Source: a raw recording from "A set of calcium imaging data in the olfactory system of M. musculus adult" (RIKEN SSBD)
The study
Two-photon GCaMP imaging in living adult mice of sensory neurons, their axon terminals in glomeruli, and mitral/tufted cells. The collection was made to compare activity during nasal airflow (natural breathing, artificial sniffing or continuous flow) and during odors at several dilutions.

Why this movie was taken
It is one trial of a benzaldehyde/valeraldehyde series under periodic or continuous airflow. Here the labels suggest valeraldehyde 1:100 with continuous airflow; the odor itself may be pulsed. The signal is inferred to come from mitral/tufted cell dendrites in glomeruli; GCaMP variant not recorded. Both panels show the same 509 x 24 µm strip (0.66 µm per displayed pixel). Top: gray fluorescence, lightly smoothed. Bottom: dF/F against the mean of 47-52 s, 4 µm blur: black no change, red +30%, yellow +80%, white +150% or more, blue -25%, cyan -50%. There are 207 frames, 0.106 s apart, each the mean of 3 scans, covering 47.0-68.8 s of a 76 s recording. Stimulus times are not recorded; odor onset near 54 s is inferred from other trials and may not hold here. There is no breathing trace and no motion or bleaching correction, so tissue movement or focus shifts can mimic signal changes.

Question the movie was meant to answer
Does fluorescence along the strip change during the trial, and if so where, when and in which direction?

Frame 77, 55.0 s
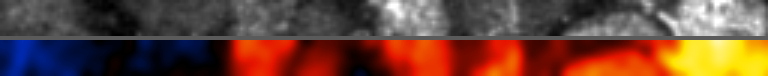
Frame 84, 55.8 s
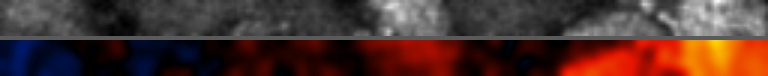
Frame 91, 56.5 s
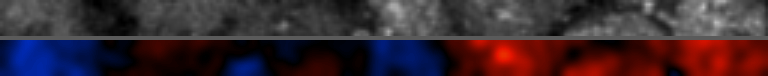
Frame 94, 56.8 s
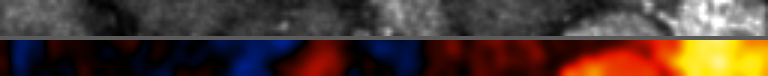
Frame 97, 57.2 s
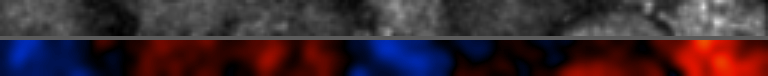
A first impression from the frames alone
One dendrite fires with its glomerulus, slightly after it, or alone. Seen: the same curved, forked process stands out at 55.0 s in the first odor volley and at 66.3 s. It stands out again at 68.7-68.8 s, when the tuft around it is at or below its mean. At 66.2 s the whole tuft is already up but the process is not distinct; one sample later it is the brightest structure in the tuft. The tuft bursts at 67.4 s and 68.3 s without it standing out. Known: mitral/tufted cells of one glomerulus share excitation but can respond differently. Inference: one neuron has its own spike threshold or excitability. The tuft burst may trigger it at 66.3 s, while at 68.8 s it fires without visible glomerular drive. A juxtaglomerular cell expressing GCaMP is an alternative. The solo event is the unusual part, because glomerulus-wide bursts are normally taken as the unit of activity here.

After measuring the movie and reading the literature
Thin branch lights up without its glomerulus
In a mouse olfactory bulb, one thin forked branch of a nerve cell flashed five times in six trials: three times together with its surrounding glomerulus or just after it, and twice when the surroundings did not brighten, though both of those came shortly after a burst of the whole glomerulus.

What cannot be tested comes first: this 24 µm strip shows neither the cell body nor the labelling line, so the cell type, its spikes and its inputs are inferred. A test of whether the branch acts independently of its glomerulus did not establish that it does.

The observation itself holds. Inside one glomerular tuft, a thin forked process lights up along its visible length within one 0.1 s sample. It does so at 55.0, 66.3 and 68.7 s in the main movie. At 66.3 s it follows the tuft by one sample; at 55.0 s no lag is resolved. At 68.7 s it rises from 0.15 to 1.24 dF/F while the far tuft does not rise. The tuft was then still 11-19% above baseline, not below its mean as first reported.

It repeats in two of five other movies: with a tuft burst at 48.2 s in movie 37, and alone at 54.1 s in movie 34. That makes five clear events in three of six trials, two of them solo; movie 33 may hold a weak sixth. Because the first outline was drawn from an event, I repeated the search with an outline taken only from movie 34: it recovered the same events in the main movie and movie 37. Landmarks show no shift at the main solo event and nothing is saturated there; movie 37 is less clean, with an apparent edge shift as the tuft brightens. Averaging scans can blur the lag but cannot draw the same fork in three files.

Only 3 of 54 testable tuft bursts show the process brighter than its surroundings. Several measurements count against a cell firing on its own schedule. The three recruiting bursts are larger than most (permutation p 0.017), although bursts of 1.10, 1.17 and 1.55 without recruitment exclude one fixed threshold. Both solo events came about 0.42 s after a tuft burst, which could be delayed firing; with two cases found after the fact, chance remains possible. Event onsets met tuft rises in three of five cases, p 0.09, so neither coupling nor independence is proven. In ordinary bursts the process pixels follow their neighbours closely, from background light or from the process itself, so it cannot be called silent.

I commit to one neuron with calcium events beyond those of its tuft (0.9), probably a mitral or tufted dendrite (0.6). A juxtaglomerular cell or a passing process remains possible.

The probable source paper could not be opened (cited). Sister tufted cells of one glomerulus are already known to differ in timing (PMC6597857). What is left as new is small: one process, seen twice, brightening while the rest of the visible tuft does not. Searches covered titles and abstracts only. Raw-rate, full-length data and tracing to the soma would decide the rest.

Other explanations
(a) Juxtaglomerular cell (periglomerular or external tufted) carrying GCaMP, about 0.2. For: thin, rare, separate events. Against: the record describes mitral/tufted labelling, but the driver line is not recorded.
(b) Process of a cell belonging to another glomerulus, passing through, about 0.1-0.15. For: it leaves the strip at both edges and is in excess in only 3 of 54 bursts. Against: it forks inside the tuft; 3 of 5 events are joint (p 0.09, weak).
(c) Same-glomerulus cell with a variable threshold, or a delayed (rebound or network) event after bursts: compatible with the best explanation, favoured by the amplitude bias and the 0.42 s delay, but n=3 and n=2.
(d) Motion or focus, below 0.03: the main solo event has zero measured shift on both sides, nothing else in the strip changes, and the branch decays smoothly in complete events. Movie 37's -0.85 px shift estimate is at the brightening tuft edge, so that event is the weakest on this test.
(e) Splice, noise, saturation or mask circularity, below 0.02: repeated in three files, unsaturated, recovered with an independent mask.
(f) One fixed tuft-amplitude threshold: contradicted by bursts of 1.10, 1.17 and 1.55.

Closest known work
Nearest opened: PMC6597857 (passages): in vivo two-photon GCaMP6f; sister tufted cells of one glomerulus differ in onset latency and time to peak. Same: single cells depart from the shared glomerular signal. Differs: somata and inhalation-triggered averages. Left as new: one process seen twice with a large calcium event while the rest of the visible tuft does not rise. PMC5890244 (passages): sister M72 mitral/tufted units respond diversely; electrophysiology. PMC8059884 (passages): spontaneous glutamate and M/T calcium transients of a glomerulus correspond closely but not perfectly; whole-glomerulus scale. PMC6175855 (passages): few mitral cells respond when one glomerulus is driven; somata. PMC3578271 (passages): about 90% of odor-responsive juxtaglomerular neurons fire without odor, supporting rival (a). PMC7378796 (passages): single M/T sniff-locking; somata. PMC3610170 and PMC13116878 (passages): glomerular or population scale. PMC8270923 (abstract only): axons within one Xenopus glomerulus; presynaptic.

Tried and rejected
Withdrawn from the first draft: 'burst size does not predict recruitment' (AUC 0.85, p 0.017) and 'loosely tied, on its own schedule' (not established). The amplitude test rests on 3 recruited bursts, pools trials, and could be slightly helped by process light reaching 'far'. Recruitment by burst threshold: 3/58 at 0.2, 3/54 at 0.25, 3/46 at 0.35, 3/32 at 0.5, 2/14 at 0.7. Template fit with shift terms gave the same events, but its negative values in bursts are model leakage. NMF isolated the fork, with its large peaks at the five events and small ones in other bursts; other components largely followed the tuft. A search for other local jumps found a few elsewhere, including a bright spot near column 168 that jumps in tuft bursts and unexamined ones at columns 69, 121, 160 and 231; whether other branches act alone is untested. >5 MAD flags in movies 33 and 34 during strong odor were discounted as scaling residue. The a check null SD is inflated by real bursts and gives no tight bound.
Could processing have made it? Averaging 3 scans and light smoothing blur timing and could hide or exaggerate a lag below 0.1 s, but cannot draw a fork in three files. The coloured dF/F panel was not used. A single optical section cannot show whether the rest of this cell, or tuft above, below or beyond the 24 µm strip, was active. The 22 s excerpt cuts off the last event and lowers all counts.

